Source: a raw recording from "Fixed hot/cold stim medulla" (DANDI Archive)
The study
The authors image calcium in neurons of live larval zebrafish by two-photon microscopy while the water flowing past is warmed and cooled, and ask how neurons of the medulla represent hot and cold.

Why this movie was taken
It is one of many recordings; optical planes through the hindbrain were filmed one after another, each during its own run of the same roughly 18 min temperature sequence. This is plane index 1 of fish 95 (6 days post fertilisation, nac -/-; Elavl3-H2B:GCaMP6s), aimed at the medulla; neighbouring regions may be in view. The indicator sits in neuronal nuclei: each small spot is a nucleus, brighter when its neuron is active. One grey panel, 0-1068 s, 171 frames, each a 6.3 s average, so faster events are blurred; 0.893 µm per pixel. Approximate temperatures: about 25 °C at first; 18.4 by 78 s; 25.1 by 106 s; 30.7 by 163 s; 28.8 by 196 s; 33.8 by 228 s, drifting to 32 by 320 s; 18 from 413 to 497 s; about 25 from 537 to 625 s; about 32 from 655 to 747 s; 25.7 by 806 s; 18 from 921 to 971 s; 29 by 1022 s; 25.2 by 1051 s; 29.9 at the end. Fixed contrast, light smoothing; no motion or bleaching correction; focus may drift. Orientation may be rotated or mirrored. Not chosen for its content; it may be uneventful.

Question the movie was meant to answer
Does the activity of neurons in this plane change with water temperature, and if so which nuclei, when, and in which direction?

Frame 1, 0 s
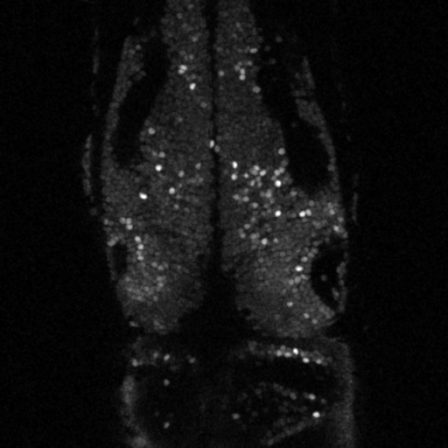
This is the hindbrain of a living zebrafish larva, packed with thousands of neurons on either side of a dark midline. The tissue tapers toward what is probably the spinal cord, so the broad end would face the midbrain. Beyond a cleft there, ribbons of nuclei border dark territory, possibly tectum or cerebellum; the dark lateral pockets within the hindbrain are probably neuropil, where axons and dendrites meet and few nuclei lie.

In larval zebrafish, heat and cold are detected largely by trigeminal and other somatosensory neurons, whose axons enter the hindbrain; medullary circuits there can turn temperature and its rate of change into altered swimming. Spiking admits calcium, which brightens nuclear H2B-GCaMP6s slowly and lets it fade over seconds. The coming swings between about 18 and 34 °C will test which neurons prefer warming, cooling or steady temperature.

Now, near 25 °C, most neurons show low signal, while a scattered minority glow, densest in mid-hindbrain on one side and along the ribbon beyond the cleft. These cells may be spontaneously or tonically active, or simply rich in indicator; one frame cannot separate these. The left-right imbalance could likewise reflect a tilted plane rather than lateralised activity.

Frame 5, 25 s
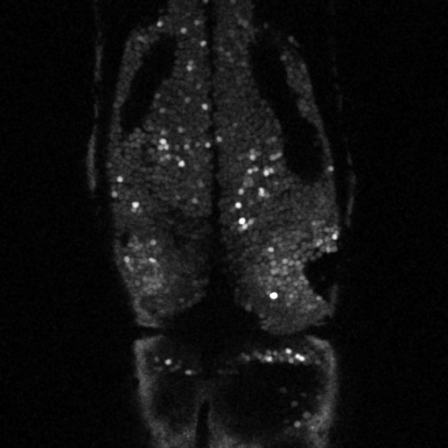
The plane has slid to a different depth within the hindbrain, so most of the apparent turnover of active neurons since the start reflects different cells being sampled. The anatomy itself changes: the lateral neuropil pockets are reshaped, the cleft becomes sharper, and a midline slit opens between paired dark territories beyond it, which fits the tectum better than before. Most of this shift happens by 13 s, then slows, so the 0 s pattern is a poor baseline for the nuclei now in view.

From 13 s some nuclei can be followed, and they do not change together. Two lateral neurons on one side stay bright to 19 s and fade by 25 s, while a nearby pair holds its signal; across the midline, a medial neuron brightens progressively. Such independent changes suggest ongoing spontaneous firing, though residual focus drift could contribute. The water is still steady near 25 °C, so this turnover is baseline behaviour rather than a response to cooling.

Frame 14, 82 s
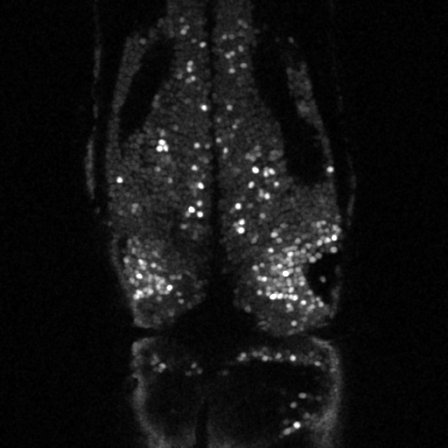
As the water cools towards 18 °C, neurons in the front hindbrain, just behind the cleft, are recruited on both sides, the first population-scale change that fits a response to cooling. One side is already brighter by 38 s and builds; the other stays modest until about 50 s, rises clearly by 63 s, and both are strong at 75-82 s. These crowded lateral nuclei may include cerebellar granule cells. The gradual build-up could reflect more cells firing as cooling continues, plus slow nuclear calcium accumulation.

Farther back, a small medial cluster switches on between 50 and 63 s and stays active, while many neighbours remain dim, so recruitment is selective.

Focus shifts again after 63 s: the neuropil border changes, so some nuclei newly bright near the spinal end may have entered the plane. The rise before then is harder to blame on drift. Cooling rate, absolute cold, and arousal or attempted swimming remain possible drivers; rewarming should help separate the first two.

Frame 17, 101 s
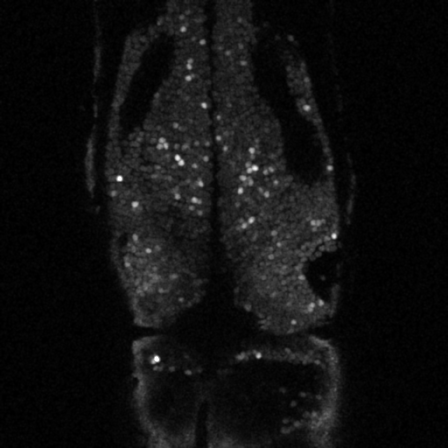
As rewarming begins, the front hindbrain population recruited during cooling falls silent, which strengthens its link to the temperature swing. The nuclei dim on both sides by 88 s, further by 94 s, and nearly merge with their neighbours by 101 s. Pocket and cleft outlines hold, so focus drift is an unlikely main cause. The side with the small dark pocket at its edge loses signal sooner. Nuclear calcium clears over seconds, so firing probably fell near the start of rewarming, while the water was still cool. That leans toward a cooling-rate signal, but an absolute-cold threshold or inhibition by warming is not excluded.

Farther back, activity changes hands: the small medial trio and several midline neurons fade, while a few others brighten, including an adjacent pair clear by 101 s and a group across the midline from 94 s. These are candidate warming-responsive cells, although spontaneous firing could explain one occurrence. One lateral neuron stays bright throughout this rewarming; it had come on during the cooling at about 57 s, but its position was also bright at 13-19 s in steady 25 °C water, so its tie to temperature is unclear.

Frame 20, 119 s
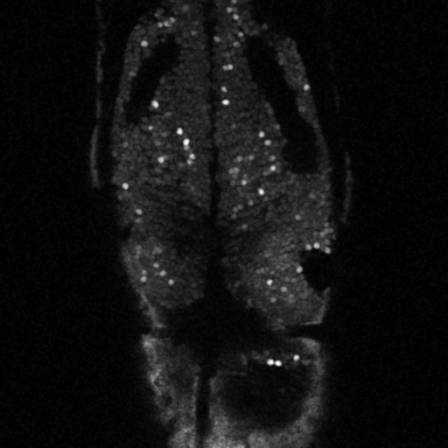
Neurons across much of the mid-hindbrain fire in a brief, nearly synchronous burst as the water returns to about 25 °C. At 107 s nuclei brighten on both sides of the midline and in the lateral groups. Many are still bright at 113 s, but most have faded by 119 s, plausibly as calcium clears after firing drops. The front hindbrain near the cleft joins only weakly, so this is not the cooling population reactivated.

The burst frame is smeared, as if the fish moved, so a swim or struggle with accompanying motor and arousal activity is probably at least as good an explanation as warming. Movement also brought different cells into view: beyond the cleft, one dark territory shrinks away.

Some neurons outlast the burst. One beside a neuropil pocket stays bright from 107 s, while two in a medial chain brighten between 113 and 119 s. The earlier warming-responsive pair can no longer be followed confidently, so that idea remains untested.

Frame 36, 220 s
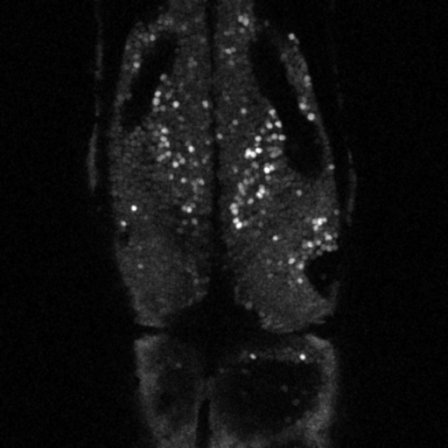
Heating now recruits a distinct population: columns of mid-hindbrain neurons between the midline and the neuropil pockets, mainly on the side with the hook-shaped chain. They are quiet at 151 s, active by 157-163 s as the water passes about 29 °C on its way to 31 °C, partly active through the small dip towards 29 °C, and strongest at 213-220 s as it nears 34 °C; the opposite column changes less. A cluster beside the small dark pocket follows the swing more closely, weakening at 188-201 s and returning at 220 s. Warmth plus a warming-rate component would fit both, though slightly smeared nuclei at 157 s suggest movement, so arousal or swimming could contribute.

Neurons lateral to the neuropil, toward the spinal end, behave differently: they light up on both sides by 170 s and peak near 190 s, then drop abruptly at 207 s just as the plane shifts, so it is unclear whether they adapt or were resampled. The front cooling population stays mostly quiet in the heat. One side is transiently active at 125-138 s, when the water slips from about 25 to 24 °C, so even mild cooling may drive it.

The hook-shaped chain stays recognisable from about 160 s and brightens to 220 s.

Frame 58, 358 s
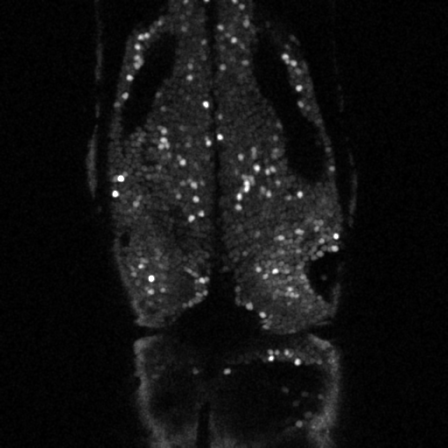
During sustained heat the medulla divides into weakening and persistent neurons. The paired medial columns weaken by 245-264 s, close to the 34 °C peak, then hold a lower signal to 333 s while the water is still near 32 °C, which fits a warming-rate burst plus a smaller warmth-related component. The neurons lateral to the neuropil near the spinal end relight on both sides by 245 s and stay active, so their dip at 220 s was temporary or due to the plane shift; they may integrate heat slowly. A few front hindbrain cells also fire steadily from about 283 s in this heat, so that region is not uniformly silenced by warmth.

Between 333 and 358 s the pattern reorganises. Front hindbrain neurons light up on both sides, as do nuclei along the ribbon beyond the cleft and a midline pair, while column neurons bordering the neuropil dim and some medial ones brighten. Cooling has been under way since about 320 s and the water is only at about 26 °C, so this recruitment well above 18 °C favours a cooling-rate signal or loss of warmth. Movement, arousal or the accompanying focus change could contribute.

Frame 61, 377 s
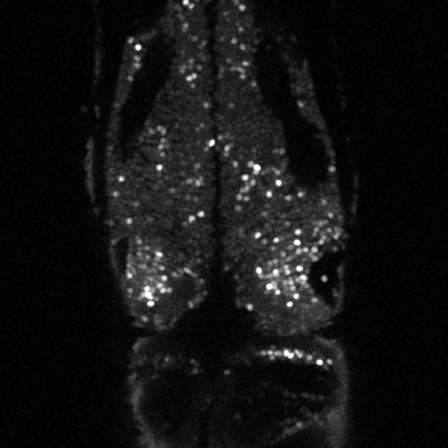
Cooling now recruits the front hindbrain on both sides, as it did in the first cold swing, and repetition makes a chance or purely spontaneous event less likely. More nuclei join at each step from 358 to 377 s, as does the ribbon beyond the cleft, though one side of that ribbon is much stronger. The water should be falling from 32 °C but not yet at 18 °C, so falling temperature or loss of warmth drives these cells better than an absolute-cold threshold.

Meanwhile, the lateral neurons near the spinal end lose signal, clearly on one side by 371 s and less completely on the other, consistent with withdrawal of heat drive. Medial neurons are mixed: one pair and the hook-shaped chain peak around 364-371 s, then weaken, while other cells brighten, including a new set toward the spinal cord by 377 s.

One edge pocket widens and the midline slit beyond the cleft fades, so a focus shift contributes to single-cell changes, but less plausibly to the stepwise bilateral rise.

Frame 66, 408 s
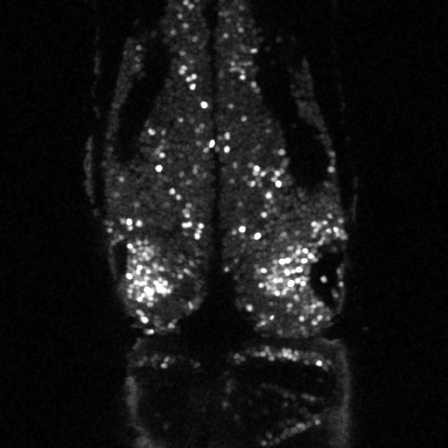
Cooling drives the front hindbrain to its strongest bilateral activity so far. On the side with the slit-like pocket, which lagged at 377 s, scattered active nuclei fill into a dense patch by 402-408 s; across the midline the rise is smaller and more cells light up near the cleft. More neurons probably cross threshold as the water nears 18 °C, while nuclear calcium accumulates.

Medial neurons join in sequence. A diagonal chain toward the spinal end and a pair beside the midline brighten by about 390 s and stay active. A tight cluster just behind the front population switches on later, mainly between 396 and 402 s, after a neighbouring pair had faded. Such late onset could mark a colder threshold, though slow integration or motor activity might also explain it.

The heat-linked lateral neurons near the spinal end keep fading. The main outlines hold, so drift explains little of this. The coming 18 °C plateau should separate cooling-rate from sustained-cold responses.

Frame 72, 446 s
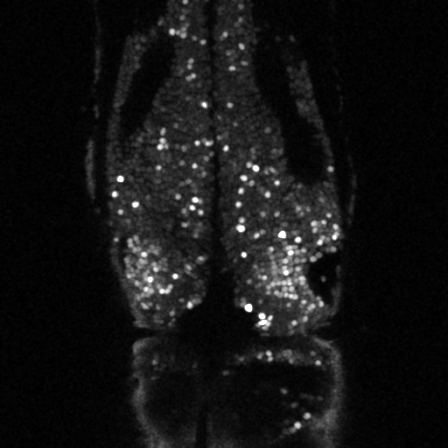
As the water settles at 18 °C, the front hindbrain thins out: its neurons are densest as the temperature stops falling, then fewer are bright although the cold persists. The side with the slit-like pocket peaks around 408-415 s and dims progressively from 421 s, while the other side retains more signal, with many nuclei at moderate levels by 446 s. This could be adaptation of a cooling-rate response over a sustained-cold component. But the plane begins to slide back at about the same time, closing the slit-like pocket and reopening the midline slit, so some cells simply leave it and adaptation cannot be separated from resampling here. The late-joining cluster just behind this population disappears over the same period, which says little about its threshold.

Other neurons appear. Beside the cleft on the more persistent side, one medial neuron brightens by about 421 s, before the plane has moved far, and stays strong, and its neighbours join by 433 s; several lateral cells across the midline rise from 433 s. These may encode sustained cold or integrate slowly, although arousal could contribute.

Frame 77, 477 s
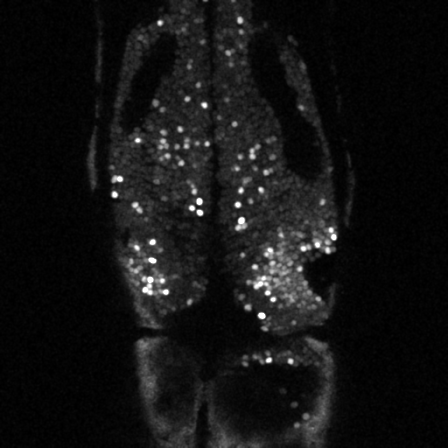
At constant cold, the front hindbrain keeps firing. On the side with the slit-like pocket, the moderately active nuclei thin out to about 452 s, but overall bright-cell activity then recovers by 477 s as a few, including two bright by 471-477 s, become strong. Across the midline the dense patch remains active, with brightness shifting toward its medial edge. About a minute into the 18 °C plateau, when temperature is not changing, activity still far exceeds the 25 °C level, so cold itself drives these neurons substantially, though slow integration or arousal could also maintain them.

The medial neuron beside the cleft fades from about 465 s, so its response was transient or it left the plane; one close neighbour stays bright. A midline trio is bright from about 446 s and strong by 465 s, with a chain opposite it. The trio sits where the small medial cluster fired in the first cold swing, while the water was still falling through about 21 °C, so its apparent late arrival probably reflects the plane returning to its depth rather than a delayed response. It remains a good candidate for cold. Lateral neurons on the trio's side also stay bright, with another joining by 459 s; one of these positions was active in earlier heat too, so it is less specific.

The edge pocket opens and the tectal outlines change gradually, so focus drift accounts for much of the turnover.

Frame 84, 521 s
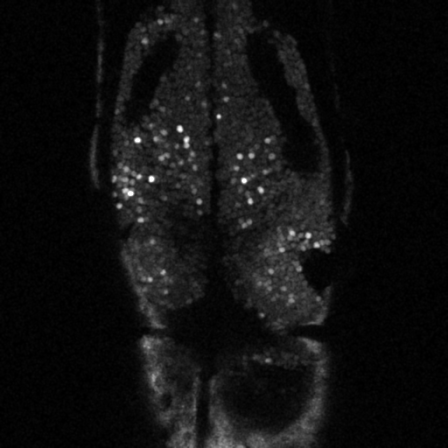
Rewarming shuts down the neurons that stayed active through the cold. The front hindbrain holds its activity to about 503 s, then fades on both sides from 509 s and is mostly quiet by 521 s, while the water should still be below 25 °C. Because temperature was steady beforehand, a cooling-rate signal alone cannot explain what was lost; a sustained-cold drive, withdrawn or inhibited by warming, fits better. The midline trio and the chain opposite it behave similarly, dimming mainly at 515-521 s, so they remain good sustained-cold candidates.

The lateral neurons on the trio's side do not: a cluster fires at 484-490 s in constant cold, subsides by 503 s and returns at 521 s. That weakens my sustained-cold suggestion for this group and hints at spontaneous or motor-related bursts.

Some neurons bordering the edge pocket stay bright, and a few medial cells brighten between 509 and 521 s, possibly with warming. Focus changes, clearest at 521 s, exaggerate the late turnover, but the decline begins earlier.

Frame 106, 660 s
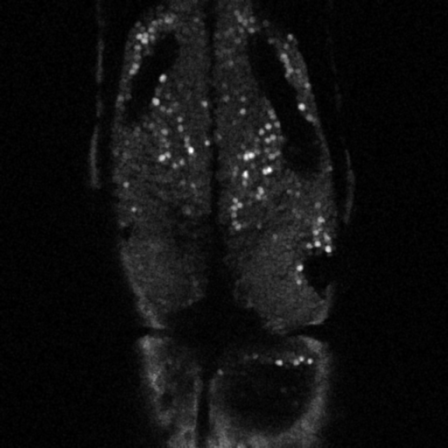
Reheating switches the medulla from sparse activity at 25 °C to its warm pattern, for the second time. Through the plateau, the lateral burst on the former trio's side is gone by 547 s, medial columns hold moderate activity, and scattered front hindbrain neurons take turns, including a short row active at 616 s. That turnover at constant temperature looks spontaneous.

Between 635 and 660 s, as the water rises to 32 °C, neurons lateral to the neuropil light up on both sides, the hook-shaped chain returns, and columns strengthen, especially on the chain's side. The front hindbrain falls below its 25 °C activity to near silence, suggesting that warming inhibits it or removes residual cool drive. Cells at the edge pocket brighten meanwhile, so general dimming is unlikely.

The lateral neurons' onset within about 25 s weakens my slow-integration idea. The ribbon beyond the cleft, active during cooling, also brightens here, so it is not cooling-specific; arousal could drive it.

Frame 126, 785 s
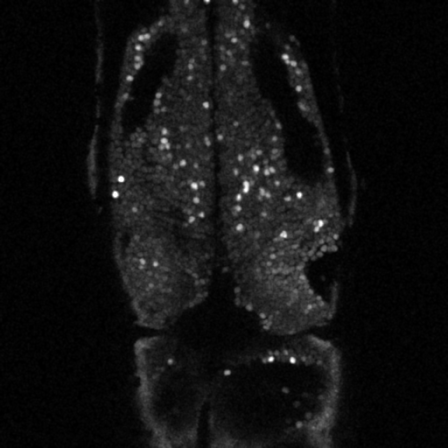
Through the 32 °C plateau, the medulla's warm-active neurons keep firing, then the pattern reorganises as cooling begins. The columns bordering the neuropil and the neurons lateral to it hold most of their signal from 660 to 766 s, favouring a sustained warmth signal; the lateral neurons even peak near 754-760 s. Some of the columns' decline after the first 34 °C peak, which I called adaptation, may therefore have tracked the falling temperature.

Other cells are less tied to heat. A lateral front hindbrain cluster flickers between about 672 and 697 s and is gone by 704 s, which looks spontaneous or motor-related. The hook-shaped chain rises and falls several times between 684 and 716 s and is dim at 722 s, but small shifts of the plane accompany some of these changes, so they need not be firing.

By 785 s, with the water near 28 °C, columns next to the neuropil dim while neurons nearer the midline brighten on both sides, as in the previous cooling. A similar medial pattern appeared briefly at 704-710 s in steady warmth, when the plane moved slightly the same way, so part of this reorganisation may be resampling rather than cooling. The front hindbrain rises only sparsely so far, and sharper nuclei with altered tectal outlines show the plane moving again.

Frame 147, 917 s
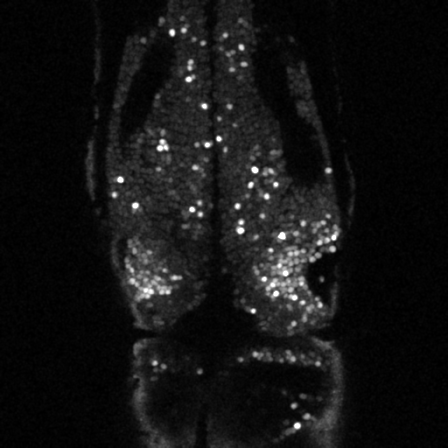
Cooling recruits the front hindbrain for a third time, now in two separable steps. As the water falls from 32 to about 26 °C, only scattered neurons on both sides join by 804 s. They then change membership and weaken toward 873 s while the water drifts near 25 °C, so falling temperature had been driving them. Activity rebuilds bilaterally from about 880 s and becomes dense by 917 s as the water nears 18 °C. The two ramps are almost equally steep, about 0.11 and 0.12 °C per second, so the stronger second response points to cold itself adding drive.

The lateral neurons near the spinal end dim from 804 s and are nearly silent by 917 s, again consistent with lost heat drive. Medial column activity drops by 829 s. Between 892 and 905 s, as the water passes about 21 °C, the midline trio and the chain opposite it switch on, before the cold plateau and with little change of plane; in the first swing the trio came on at a similar temperature. Cells toward the spinal cord also brighten at 892-917 s, a late cold response or motor activity. A triplet beside the neuropil stays bright throughout, largely independent of these changes.

The plane drifts back and forth during these minutes, and the edge pocket narrows by 917 s, so a focus shift exaggerates the final rise.

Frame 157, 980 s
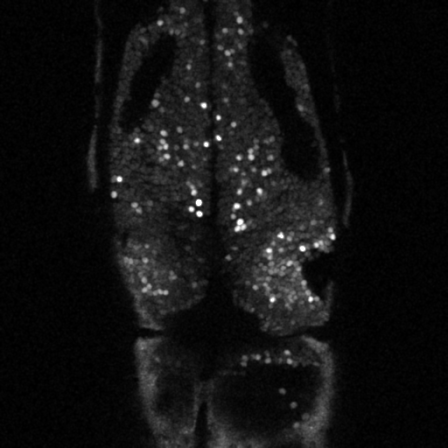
The medulla repeats its response to steady cold: the front hindbrain, the midline trio and the opposite chain all stay active while temperature is constant. With the water held near 18 °C, the front population on the side with the slit-like pocket is strongest at about 930-942 s and thins by 961-974 s. The other side keeps many active nuclei to 967 s and weakens by 980 s, as rewarming begins. The plane slides back through this period. Where its depth is comparable, front activity at 954-961 s in steady cold is no weaker than at 904-911 s during cooling. Cold itself therefore sustains much of the response; fading of a cooling-rate component remains possible but is not separable from the drift.

The midline trio and the chain opposite it, already on before the plateau, look dimmer at 917-936 s and strongest by 949-974 s, and remain bright at 980 s. That dip and recovery match the plane moving away and back, so they give no evidence of a delayed response. Their persistence just after rewarming starts fits their earlier lag, partly through slow nuclear calcium clearance.

The triplet beside the neuropil dims by 980 s, so it is not constant. Gradual closure of the slit and changing tectal outlines confirm the focus drift, which probably contributes to the late losses.

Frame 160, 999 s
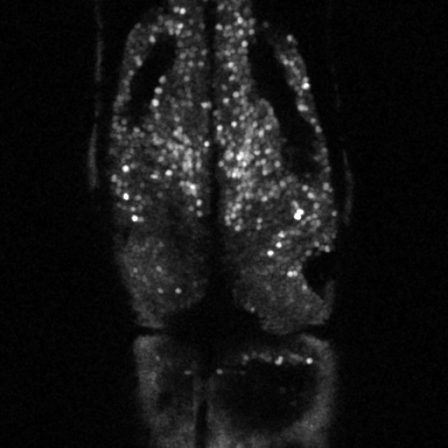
Rewarming silences the cold-driven neurons, then ignites a broad burst in the mid-hindbrain. The front population dims on both sides by 986 s, before the burst, and is nearly silent by 999 s. The midline trio and opposite chain also weaken, supporting withdrawal of cold drive or inhibition by warming.

By 993 s, neurons lateral to the neuropil and scattered lateral cells, including a pair near the edge pocket, are brightening. At 999 s the medial columns and strips toward the spinal cord join bilaterally. The water is probably only about 23-25 °C, so rising temperature explains this better than absolute warmth.

This repeats the 107 s burst, also during rapid rewarming from about 18 °C. The smeared nuclei at 993 s again suggest movement, and slow nuclear calcium would make activity peak afterwards. Warming may therefore have provoked a swim or struggle, mixing sensory with motor and arousal signals. The quiet front hindbrain argues against uniform excitation, although movement could have shifted the sampled cells.

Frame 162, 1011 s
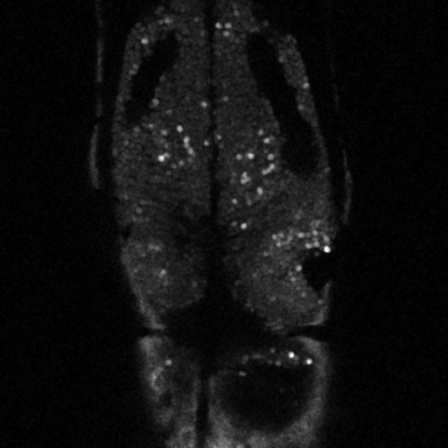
The mid-hindbrain burst ends while the water should still be warming toward 29 °C, so a simple warming-rate signal cannot account for all of it. Most medial and lateral neurons have dropped sharply by 1005 s, including those lateral to the neuropil, which had stayed active on earlier warm plateaus. A brief swim or arousal event, followed by calcium clearance, fits better, though this drop is fast for a slow nuclear indicator and a small plane shift may add to it. Two midline neurons outlast the burst and dim by 1011 s.

A sparser pattern then emerges: small groups between midline and neuropil stand out on both sides by 1011 s, several brighter than at 1005 s. Neurons bordering the edge pocket form a dense band at 1005-1011 s, as in earlier warming. The same border was at least as active in the cold, however, so the band is not specific to warming unless its cells differ between the two. The rest of the front hindbrain stays mostly quiet. Changed tectal outlines at 1011 s mean some of these cells may have newly entered the plane.

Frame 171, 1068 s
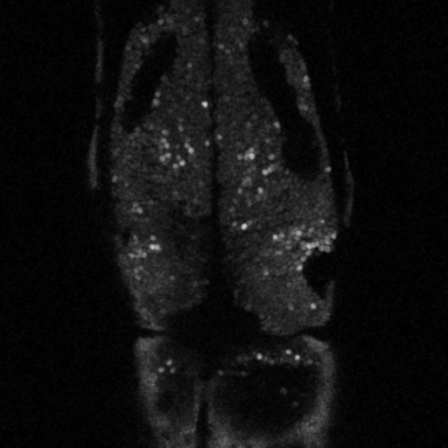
A shallow final swing leaves most temperature-linked neurons near their 25 °C level. In the front hindbrain, quiet on one side at 1017 s in 29 °C water, scattered neurons join by 1024-1030 s as cooling starts and stay modestly active on both sides to about 1049 s. Their number only matches that seen in steady 25 °C water, so this is better read as release from the quiet of warmth than as an added falling-temperature signal. Most are quiet again at 1061 s as the water rewarms, although a few return at 1068 s.

The edge-pocket band does the reverse, but weakly: it dims by about 1043 s and partly recovers at 1068 s without regaining its 1017 s brightness. A lateral cluster across the midline brightens mainly at 1068 s, when new cells also enter the plane, so it is a poor match for the band.

The medial columns barely follow the swing: near 29 °C they sit only slightly above their 25 °C activity, and they weaken a little by 1068 s despite reheating. The neurons lateral to the neuropil also stay dim throughout. Since both groups fired strongly between 29 and 34 °C earlier, brief warming to 29 °C is probably too little or too short to drive them, or they are still suppressed after the burst; loss of cells from the plane could also contribute.

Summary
Heat and cold signals, thought from other work to come largely from trigeminal and other somatosensory neurons, recruit partly separate hindbrain populations.

- Cooling and cold: Front hindbrain neurons near the cleft rise as temperature falls (38-82, 358-415, 785-816, 880-942 s), stay active at steady 18 °C, and fall silent on rewarming (88-101, 509-521, 980-999 s). Both falling temperature and cold itself seem to drive them. Their apparent adaptation on the plateaus coincides with the plane sliding back, so it is not established.
- Midline trio: It switches on as the water falls through about 21 °C (57-63, 892-905 s) and off as it rewarms (88-101, 515-521, 986-993 s). In the long cold it is seen from 446 s, once the plane returns to it. The chain opposite often joins, but was also bright at 25 s in 25 °C water.
- Heat: Neurons lateral to the neuropil are active by 170 and 660 s and persist. The medial column on the hook-chain side starts near 29 °C (157, 641 s); the opposite column is less selective. Neither group responds clearly to the final 29-30 °C.
- Broad bursts: Mid-hindbrain bursts at 107 and 999 s probably reflect movement or arousal.

Lateral cells on the trio's side are active in cold, but matching positions also light up at 13-19 s in steady 25 °C water and at about 282-345 s in warm water, so they are not cold-specific.

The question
Yes at population level; partly for single nuclei. The plane moves one way during cooling and back during steady temperature or warming, so cells enter and leave it in step with the stimulus. When frames at similar depth are compared, the front population is still far brighter below 20 °C than near 25 °C, and dimmest above 30 °C; the lateral neurons do the opposite. The trio nuclei also pass this test. Three planes of the same fish under nearly the same sequence were examined too: in the one nearest this depth, the front regions rise in all three cold periods and a lateral strip rises in heat.

For most other single nuclei, selectivity remains uncertain, because similar positions need not be the same cell. Volumetric registration and an activity-independent nuclear label are needed.

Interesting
1. *Cold may amplify the cooling response.* Two ramps of nearly equal steepness, about 0.11 and 0.12 °C per second, recruit few front neurons between 32 and 26 °C (747-806 s) and many between 24 and 18 °C (871-921 s). Their gain could depend on absolute temperature, or a steady cold signal could simply add. Moderate confidence, because the plane differs. Test: identical cooling ramps from several baselines, with depth corrected.

2. *The midline trio may act as a cold switch.* It turns on near 21 °C in two coolings and holds through steady cold, while temperature is constant. It could report cold to motor circuits, or follow arousal in cold water. Moderate confidence in the timing, low in any function. Test: slow ramps up and down at different rates with a faster cytosolic indicator, to see whether the threshold stays fixed.

3. *Broad bursts may be motor events.* Those at 107 and 999 s coincide with smeared nuclei and largely spare the front hindbrain, and 509-521 s showed none. In two other planes of this fish the largest bursts came at about 886 s during cooling and 559 s at steady 25 °C, so rewarming is neither necessary nor sufficient, though it may sometimes trigger one. Moderate confidence. Test: record the tail, then repeat under paralysis with motor-nerve recording.

